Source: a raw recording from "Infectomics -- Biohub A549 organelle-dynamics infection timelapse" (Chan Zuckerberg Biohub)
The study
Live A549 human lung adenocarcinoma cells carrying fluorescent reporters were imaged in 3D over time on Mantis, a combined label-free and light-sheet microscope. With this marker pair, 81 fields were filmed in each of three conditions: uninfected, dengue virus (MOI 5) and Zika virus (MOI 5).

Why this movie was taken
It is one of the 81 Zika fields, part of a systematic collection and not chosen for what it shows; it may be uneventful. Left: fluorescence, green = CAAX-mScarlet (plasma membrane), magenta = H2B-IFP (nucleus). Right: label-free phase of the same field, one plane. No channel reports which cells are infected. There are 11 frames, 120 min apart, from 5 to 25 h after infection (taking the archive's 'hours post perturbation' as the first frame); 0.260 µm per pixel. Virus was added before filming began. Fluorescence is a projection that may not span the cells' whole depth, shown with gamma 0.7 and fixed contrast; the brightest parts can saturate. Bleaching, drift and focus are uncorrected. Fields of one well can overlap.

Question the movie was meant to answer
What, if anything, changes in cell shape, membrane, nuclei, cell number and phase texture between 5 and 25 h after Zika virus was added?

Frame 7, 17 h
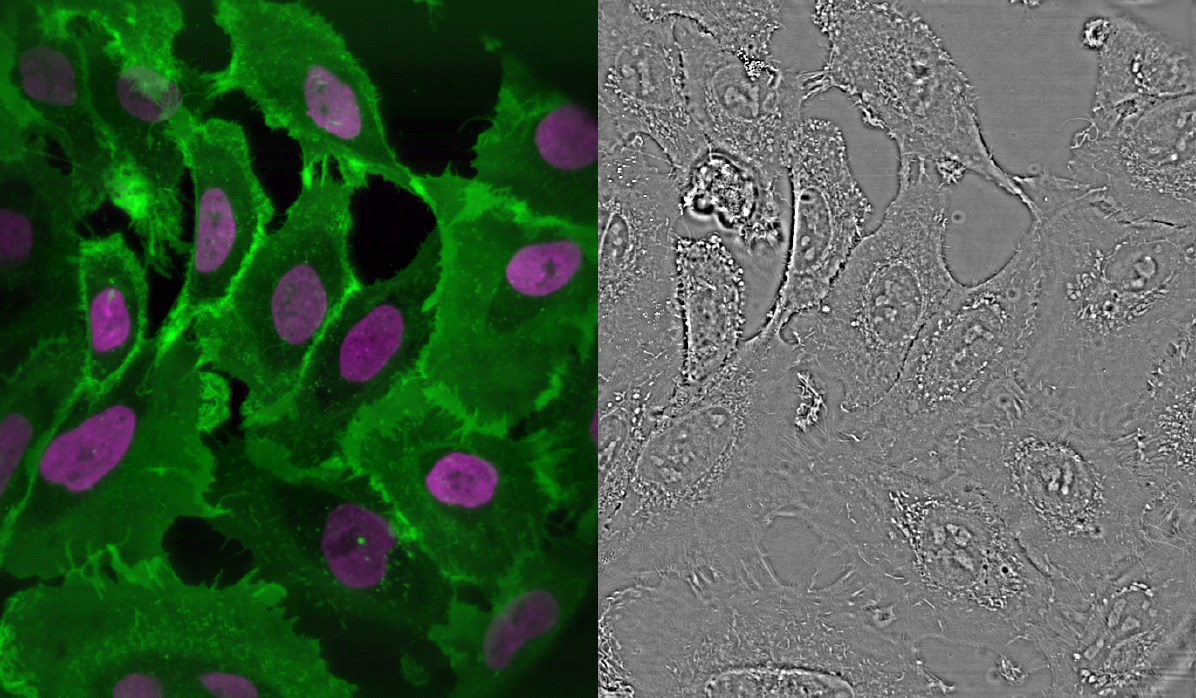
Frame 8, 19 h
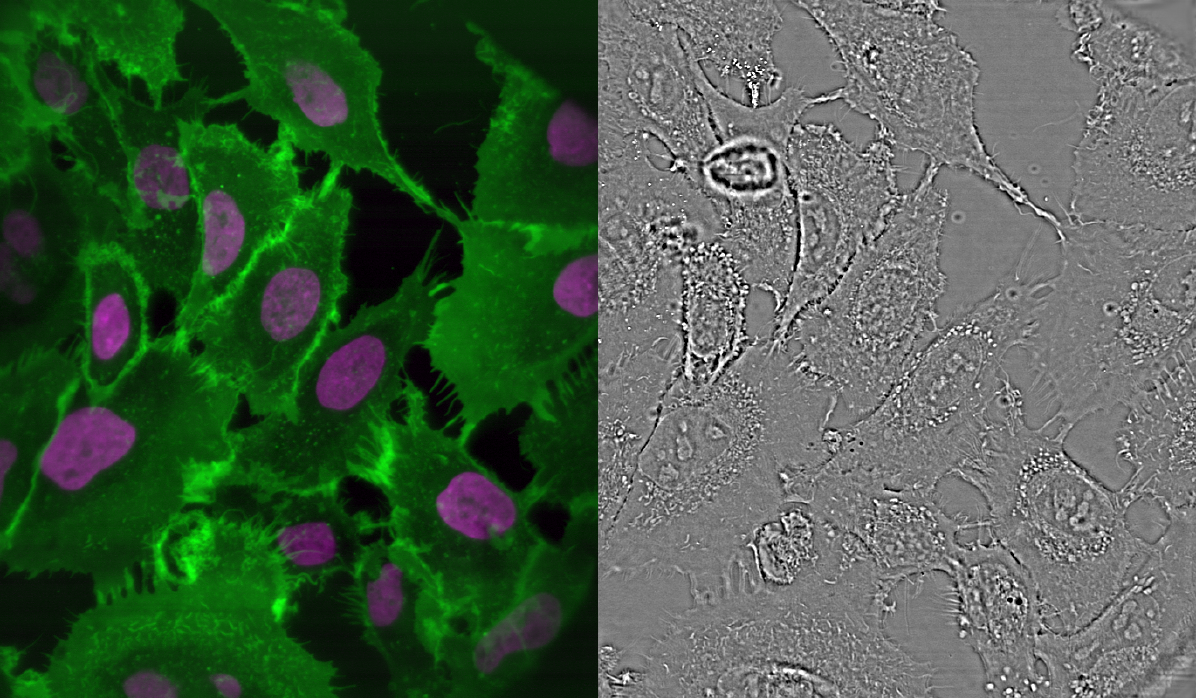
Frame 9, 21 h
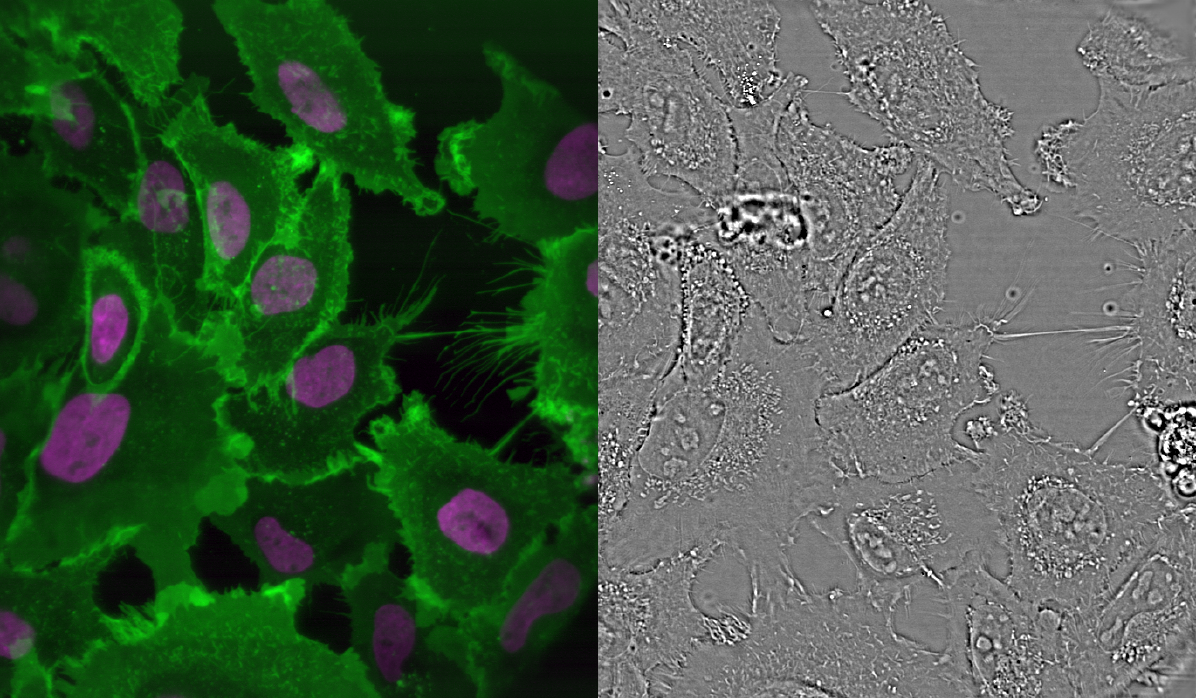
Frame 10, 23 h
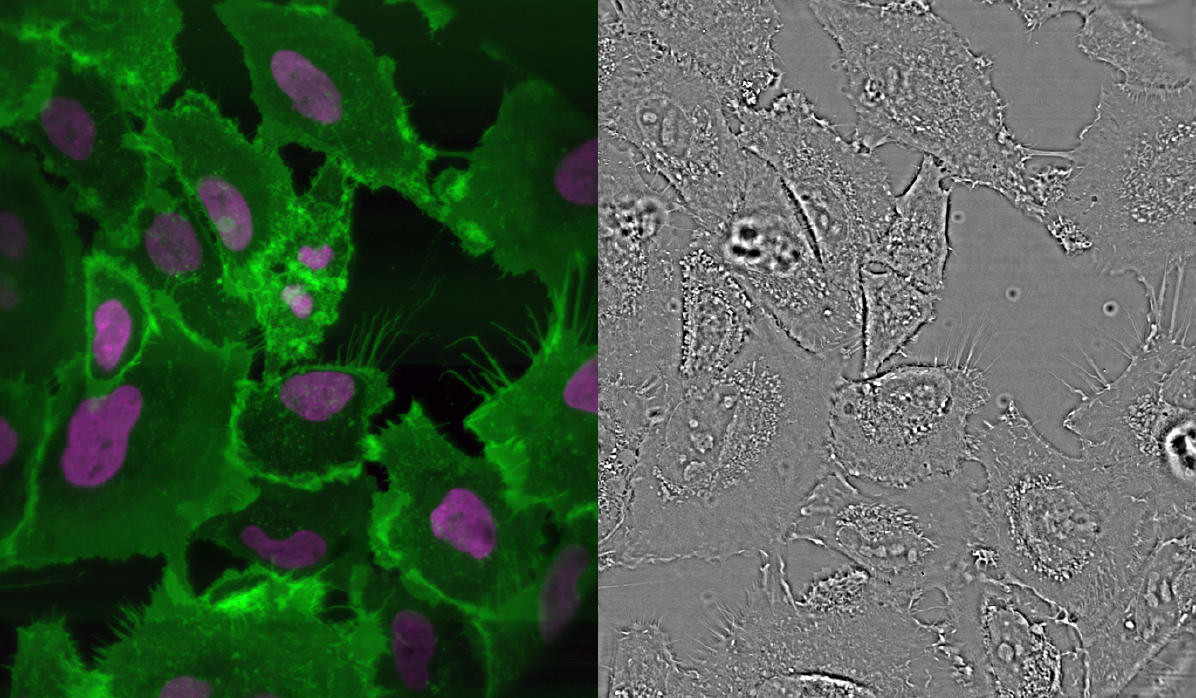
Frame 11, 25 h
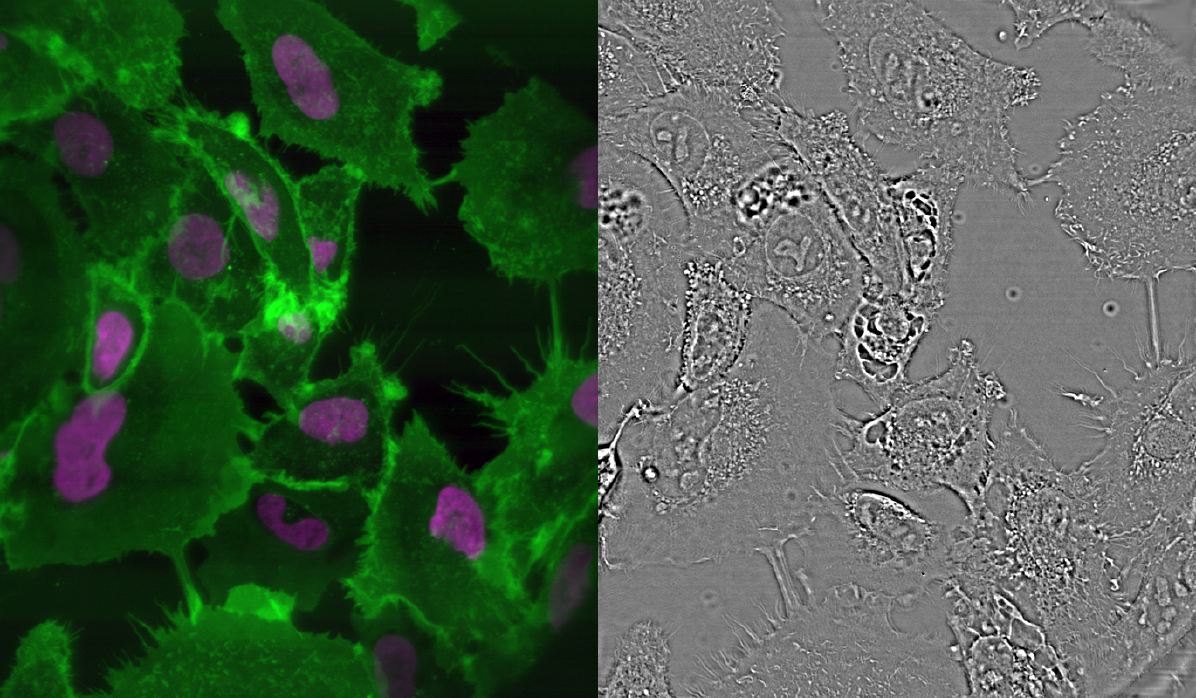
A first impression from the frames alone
Daughter nuclei stay small and lobed after division instead of re-expanding. Seen: the two H2B masses at 23 h are compact and lobed, the lower one looking nearly bipartite, and they are still only 60 to 70 µm² at 25 h. The upper-left pair in this field went from rounded at 13 h to smooth nuclei near 150 µm² by 15 h. Inference: mitotic exit may be stalling because nuclear envelope or ER membrane is limiting or vacuolated, or the chromatin is turning pyknotic. Nuclear regrowth is known to need membrane supply and import, so a virus that remodels the ER could plausibly interfere. With one pair on each side, this is a lead only.

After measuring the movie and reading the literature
Two new daughter nuclei fail to expand
In one cell division seen in a Zika-exposed culture, both daughter nuclei stayed at under half the usual size two hours after they were first seen, by which time both daughters had filled with large vacuoles; the cause is untested and no other division examined did the same.

What is untested comes first. Nothing in this movie identifies infected cells, the origin of the vacuoles, nuclear volume or death, and filming stops at 25 h. The claim therefore rests on one division.

A cell in the centre of this Zika field, with a nucleus of 213 µm² at 21 h, had divided by 23 h. Its daughters' chromatin masses were compact and lobed, 53 and 57 µm², which is normal just after anaphase. Two hours later they were still only 57 and 64 µm². This is outside the other divisions I followed: 5 of 5 other Zika pairs and 6 of 6 uninfected pairs with two frames had larger nuclei, at least 132 µm² each, by their second frame. One uninfected pair was as compact at first and expanded fully in one frame. So the first reader's observation is confirmed, but 1 of 6 against 0 of 6 says nothing about Zika as a cause.

Phase imaging shows no large vacuoles in the pair at 23 h and both daughters full of them at 25 h, packed against the nuclei. Large vacuoles also appeared in 2 of 2 other Zika fields and 0 of 3 uninfected fields opened, though each condition is a single well. I think it most likely, about 55%, that these two newborn cells were degenerating together. Failed nuclear regrowth that came first remains possible.

Several measurements go against a stronger statement. The fall in H2B signal from 23 to 25 h is matched by a non-vacuolated pair in the same field. In another Zika field a vacuolating nucleus shrank, but so did neighbours in the same frame, and the other vacuolated interphase nucleus lost only 14%. An uninfected field contains compact cells with small lobed nuclei throughout and a lobed nucleus of small parts following two compact masses. The hint that Zika daughters are smaller relative to their mothers is selected and has a counterexample.

The fluorescence is a projection that may not cover the whole cell. A taller nucleus could look small and dim. Phase outlines agree with the small size, but in one plane only, so the 3D stack is needed.

The record reports no findings. The nearest paper opened, PMC5180086, filmed death of progeny after bipolar division in Zika-infected neural progenitors. ER-derived vacuolation with paraptosis-like death in Zika infection is established (review). What remains new is one example joining the two: sisters vacuolated within one 2 h frame after division, with unexpanded nuclei. The decisive test is a blinded count of all divisions across the 81 fields per condition, with 3D nuclear volume and vacuole onset.

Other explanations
1. Specific failure of nuclear regrowth (membrane or import limited), preceding the vacuoles: about 15%. For: small before vacuoles. Against: 5 of 5 other two-frame Zika pairs reached 132-189 µm² at the second frame.
2. Projection: about 15% as main cause. A rounder, taller nucleus, partly outside the projected depth, would look smaller and dimmer; the first H2B fall fits, and membrane piles up over the lower daughter. Against: phase shows nuclear bodies fitting the small outlines, but phase is one plane and cannot give volume.
3. Spontaneous failure unrelated to virus: about 15%. For: an uninfected field has two compact cells with small lobed nuclei for 20 h (46-169 µm² as segmented, 85-104 at 25 h). In the same field, two compact masses of 67/62 µm² at 11 h were followed at that place by a lobed nucleus segmented as 63/110, 101/82 and 109/67 over the next three frames; whether this was a division is unclear. Against: no large vacuoles in the uninfected frames viewed.
4. Simply too early after anaphase: excluded at 25 h, as the pair was already separate 2 h before.
5. Segmentation or saturation: excluded for the area.

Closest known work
Nearest opened: PMC5180086 (passages), live H2B imaging of Zika-infected human neural progenitors, with more abnormal mitoses and bipolar division followed by death of progeny (Fig. 6 caption). Same: loss of progeny after an apparently normal division. Differs: neural progenitors, apoptosis, 24-72 h; no nuclear regrowth curve or phase vacuoles in the passages read; death is shown there and not here.
PMC6971992 (review, opened): summarises Monel et al. 2017 (EMBO J, not opened), time-lapse and EM of ER-derived vacuoles and paraptosis-like death in Zika-infected cells. Differs: no link to division in the passages read.
PMC7508361 (opened): vacuolation and nuclear alterations in Zika-infected myoblasts at 48 h. Differs: not after division.
PMC7354628 (opened): Zika alters nucleoporins and the nuclear envelope in Huh-7; cites kidney-shaped nuclei. A possible mechanism, not a post-mitotic size result.
PMC9555206 (abstract only): Zika-induced vacuoles in neural progenitors.
Left as new: one example of both sisters becoming vacuolated within one 2 h frame after division, with unexpanded nuclei.

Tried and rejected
Falling H2B total as a sign of chromatin loss: rejected for 23-25 h, because the other pair in the field falls equally. Nuclear shrinkage with vacuole onset in a second Zika field: rejected as support, because neighbours shrank in the same frame. A general Zika regrowth defect: not shown (1 of 6). Watershed splitting: re-measured without it, removing a false shrinkage in one Zika pair. Apoptotic fragmentation of a single nucleus: unlikely, as two separate cells follow. A possible second vacuolated newborn pair: granular cytoplasm only, nuclei 133/146 µm² at 25 h. One search found no paper joining Zika vacuolation to division, titles and abstracts only. Not run, no calls left: dengue field, the remaining two Zika fields, blinded count of divisions, 3D volume.

